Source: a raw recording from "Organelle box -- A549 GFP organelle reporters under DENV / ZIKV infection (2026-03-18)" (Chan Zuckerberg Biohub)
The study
Live A549 human lung adenocarcinoma cells, each well carrying one GFP-tagged organelle marker, were imaged in 3D every 6 h on a spinning-disk confocal. Wells were infected with Dengue virus or Zika virus, or left uninfected (two replicate wells).

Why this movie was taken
It is one of nine fields from the Dengue well C6 with the RAB11A marker, part of a systematic collection; it was not chosen for what it shows and may be uneventful. Left panel: GFP-tagged RAB11A, a marker for recycling endosomes, as the archive's maximum projection, which may not span the whole cell depth; gamma 0.7, fixed contrast, brightest parts can saturate. Right panel: label-free phase of the same field, one plane, reconstructed from brightfield. Four frames, at 0, 6, 12 and 18 h after the first; filming began a few hours after virus was added, dose not given. Scale 0.353 µm per pixel. No channel reports which cells are infected. Cells can move, divide or detach unseen between frames. Bleaching, drift and focus are not corrected. Fields of one well may overlap and are not independent replicates.

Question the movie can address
Do the distribution and brightness of RAB11A signal, and the cells' number and shape, change or stay the same over 18 h in a Dengue-exposed well, and how does this compare with uninfected and Zika fields?

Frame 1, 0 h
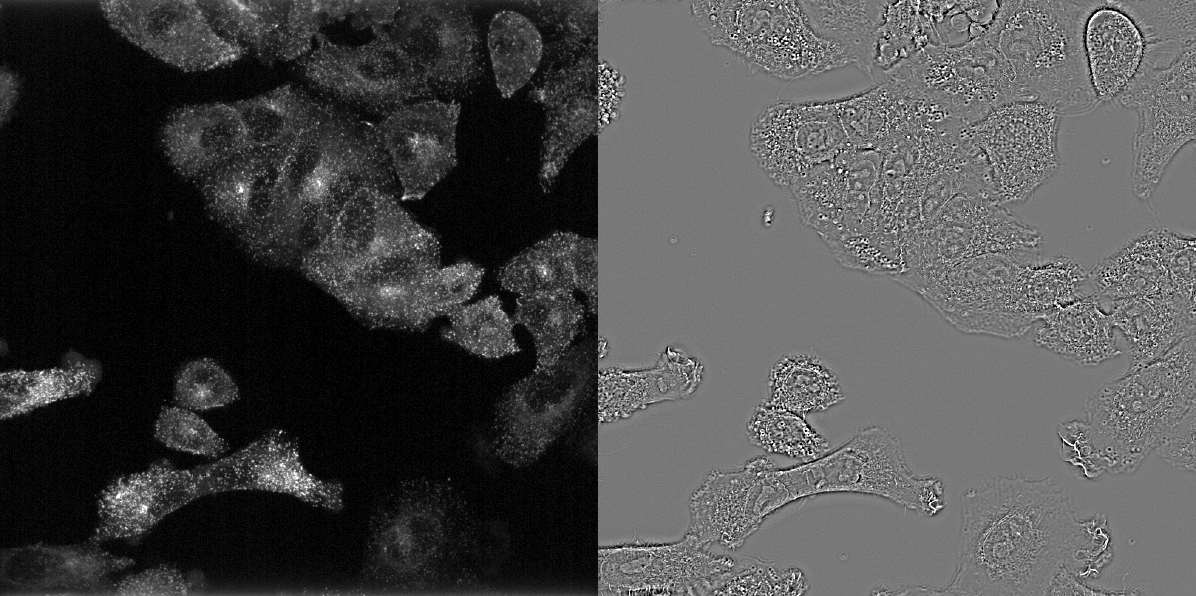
These A549 lung epithelial cells are keeping a working recycling system. RAB11A, a small GTPase, marks endosomes that return internalised receptors and membrane to the cell surface. These endosomes typically gather around the centrosome, and motors carry vesicles between there and the periphery along microtubules and actin. Here GFP-RAB11A forms fine puncta throughout the cytoplasm, and several cells add a bright cluster beside the dark nucleus, probably the pericentriolar recycling compartment. The long body near the small pair holds two nuclei in phase, so it is probably two joined cells; each crowds RAB11A on the outer side of its nucleus, while the ruffled tip at the far end holds little. Brightness differs between neighbours, which may reflect reporter expression or cell thickness as much as endosome abundance.

Most cells are spread and attached, in a cohesive island and smaller groups with open substrate between them. Phase shows ruffled edges on some, suggesting active membrane, and one compact, smooth-edged cell ringed by fine fibres, perhaps rounding for division or poorly spread. At the top edge, refractile folds and rounded outlines suggest a stressed or dying cell, already present at the start.

Dengue enters by endocytosis and replicates on ER membranes. In other cells some strains pass through RAB11 endosomes during entry (PMC3436767), and virions co-fractionate with RAB11-positive membranes on the way out (PMC7564011). The series asks whether recycling endosomes or cell survival shift over 18 h. Infection may already be hours old, so this is no pre-infection baseline, and no visible feature identifies infected cells.

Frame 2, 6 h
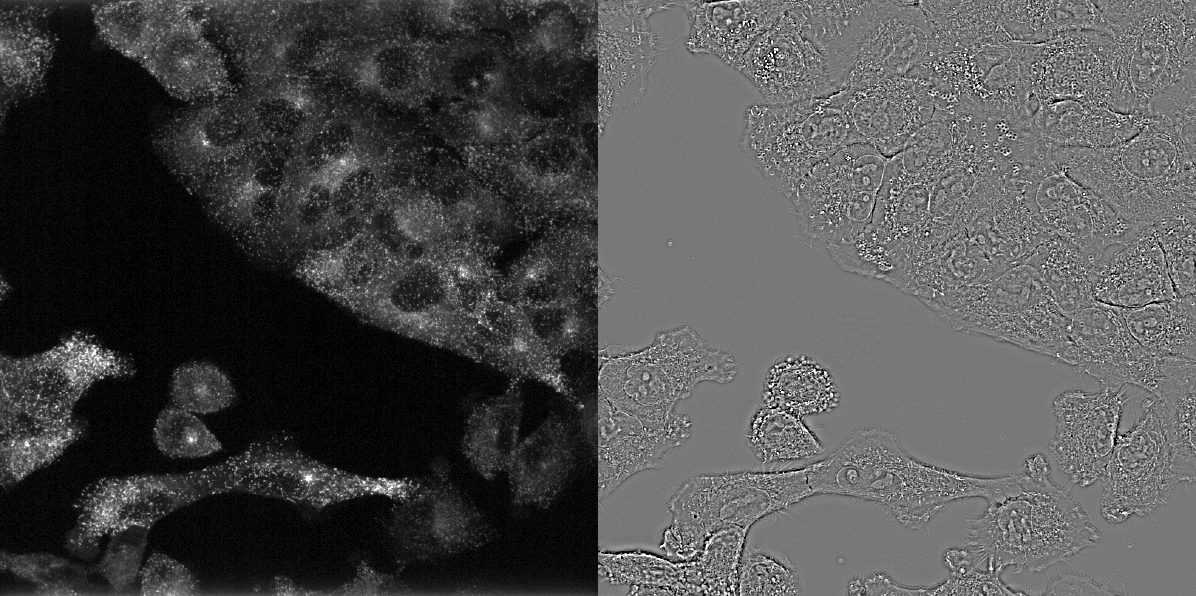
The epithelial cells have spread and closed ranks, covering about 70% of the field against nearly 60% at the start. The open substrate between the main island and the groups beside it is now mostly covered, and the island presents a smoother continuous free margin. Spreading and migration, perhaps with division or cells entering the field, could explain this; tension from an actomyosin cable may straighten the edge. The compact smooth cell is no longer recognisable, so it may have spread, divided or moved, and the refractile profiles at the top edge have gone, with flat cells in their place. Near the island's lower tip, two cells lie side by side around a cleft, possibly daughters or just rearranged neighbours.

RAB11A endosomes keep their pattern of scattered puncta with juxtanuclear clusters in some cells. The long body now shows a dark boundary between its two nuclei, supporting two joined cells. The right-hand one carries a bright juxtanuclear spot and has lengthened, and puncta that had crowded beside its nucleus now fill the extended tip, perhaps supplying membrane there.

No widespread rounding or loss is evident, so Dengue exposure has not visibly stopped spreading here, though infection remains unconfirmed.

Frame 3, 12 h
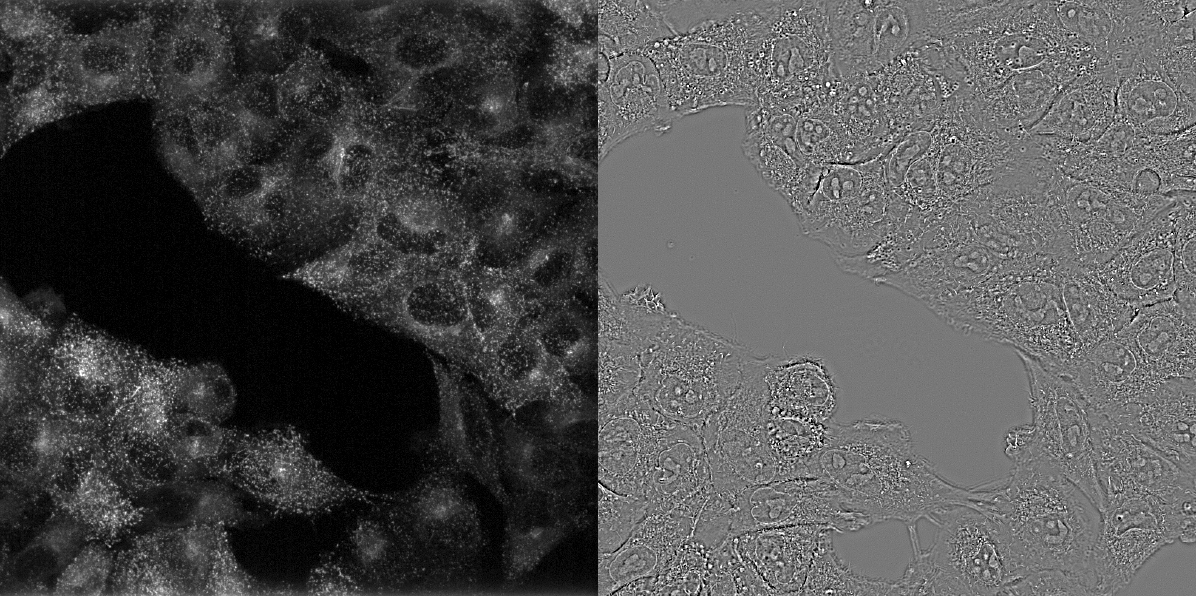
The epithelial cells are joining into one sheet, now covering about four fifths of the field. Cells from the left group have spread into the gap around the small pair and the two-cell body, and cells at the upper left now bridge to the main island. Most of the main island's margin has moved only a few micrometres, so most of the closure came from the opposite side. More cells occupy the lower left, through migration, division or both. Smooth concave margins around the remaining opening suggest actomyosin tension between adhesion points.

The two-cell body has come apart: a cell dim in RAB11A now lies between the right-hand cell and a bright cell that is probably its former partner. The right-hand cell has pulled in its RAB11A-rich tip, leaving a thin process, and now spreads its endosomes around a central spot. That tip enrichment was therefore temporary and probably followed cell shape. The small pair stays compact despite its new contacts, each cell keeping a juxtanuclear cluster. A few puncta in a bright neighbour form a short streak, perhaps a recycling tubule or vesicles along a cytoskeletal track.

RAB11A's overall pattern persists without widespread rounding, so no Dengue effect is evident.

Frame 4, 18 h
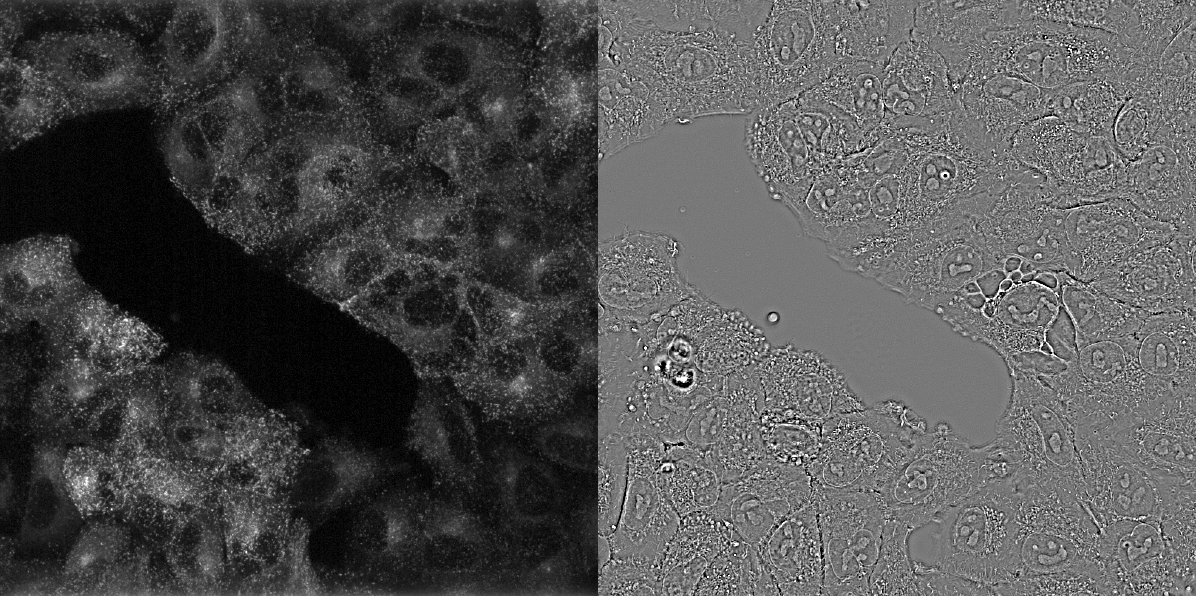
The epithelial sheet keeps closing, again mainly from the lower-left side: cells there have advanced roughly 10 to 20 µm along much of the opening while the opposite margin has shifted little, and the smaller gap below is nearly sealed. One member of the compact pair has flattened with a RAB11A cluster beside its nucleus, so its compactness was temporary; its partner remains compact.

Two local disturbances appear. Refractile round bodies within the left group suggest a dying cell or debris resting on the sheet; similar bodies occur in uninfected wells. Near the main island's margin, sharply outlined compartments, about 3 to 18 µm long, now surround the nucleus of a cell that had none at 12 h. RAB11A has fallen inside them to about the level seen over the nucleus, and lines the cell's outer borders beyond them. That placement favours large vacuoles inside this cell, though fluid-filled spaces between or beneath cells remain possible, and neither is specific to Dengue.

Elsewhere RAB11A endosomes remain scattered, with juxtanuclear clusters in some cells. The probable right-hand cell of the former two-cell body has lost its distinct central spot and thin process, and the earlier streak is no longer recognisable. Over 18 h, widespread recycling-compartment collapse or cell loss is not evident, and uninfected fields likewise fill in and keep this layout.

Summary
RAB11A marks endosomes that return internalised membrane and receptors to the cell surface, and in these A549 cells that system keeps its general layout for 18 h. At every time point RAB11A forms scattered cytoplasmic puncta, with a juxtanuclear cluster in some cells, probably the pericentriolar compartment. Individual cells rearrange it: the right-hand cell of the two-cell body holds RAB11A beside its nucleus at 0 h, fills its extended tip by 6 h, then spreads it around a central spot by 12 h, when the tip has retracted and the two cells have separated.

Meanwhile the cells turn separate groups into a nearly continuous sheet, their cover rising from about 58% to 70, 82 and 88% of the field. The main island fills in by 6 h, the lower-left cells spread and join neighbours by 12 h, and they advance further into the remaining opening by 18 h. Migration, spreading and division could all contribute; no division was caught. A refractile cell at the top edge at 0 h is gone by 6 h. At 18 h refractile round bodies suggest one dying cell or debris, and sharply outlined compartments surround one nucleus near the island's margin.

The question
RAB11A's overall distribution stays the same across all four frames, while its placement within individual cells changes. Mean brightness per cell area is flat, within about 5%. The signal becomes more even: the brightest pixels dim slightly and compact bright clusters thin from about 32 to 22 per 10,000 µm². Cell cover rises, and nuclei visible in phase go from about 30 to 45 by eye, without widespread rounding or loss.

Companion fields show that none of this marks Dengue. Two uninfected fields also fill in (68 to 96% and 76 to 100%), with clusters thinning by a similar amount (31 to 22 and 26 to 19) and brightness unchanged or slightly lower; flattening, focus or bleaching could explain it. A second Dengue field and two Zika fields reach confluence too, with little change in cluster density. One or two fields per well cannot exclude small effects. No frame identifies infected cells, the dose is unknown, and filming began after virus addition, so low infection, tolerated infection or late effects remain possible.

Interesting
1. The gap closes unevenly: the lower-left cells advance while the main island's margin barely moves (6 to 18 h). The advancing group also contains the brightest RAB11A cells. Asymmetry is clear; a link to RAB11A is speculative, since brightness may simply reflect related cells with high reporter expression. Tracking margins against GFP intensity across fields, then RAB11A knockdown, would test it.

2. Sharply outlined compartments appear around one nucleus between 12 and 18 h; RAB11A is sparse inside and lines the cell's borders outside them. Large vacuoles are the likelier reading, with fluid-filled spaces between cells the alternative. Their presence is fairly certain, their nature is not. Similar compartments appear at 18 h in both Zika fields and not clearly in two uninfected fields, but rounded outlines were also present here at 0 h, and the numbers are too small to link them to virus. In neural progenitors Zika induces vacuoles ascribed to paraptosis (PMC9555206). Membrane and fluid-phase dyes, z-stacks, viral antigen staining and counts across all fields would test this.

3. RAB11A moves from beside the nucleus into an extended tip (0 to 6 h) and disperses once the tip retracts (12 h). Recycling may feed protrusions, as the RAB11 family promotes filopodial protrusion in another cancer line (PMC10323252), or vesicles may passively fill a thick tip. Confidence is moderate for the association in this one cell, low for cause. Minute-scale imaging with a cytosolic volume marker and acute RAB11A inhibition would help.

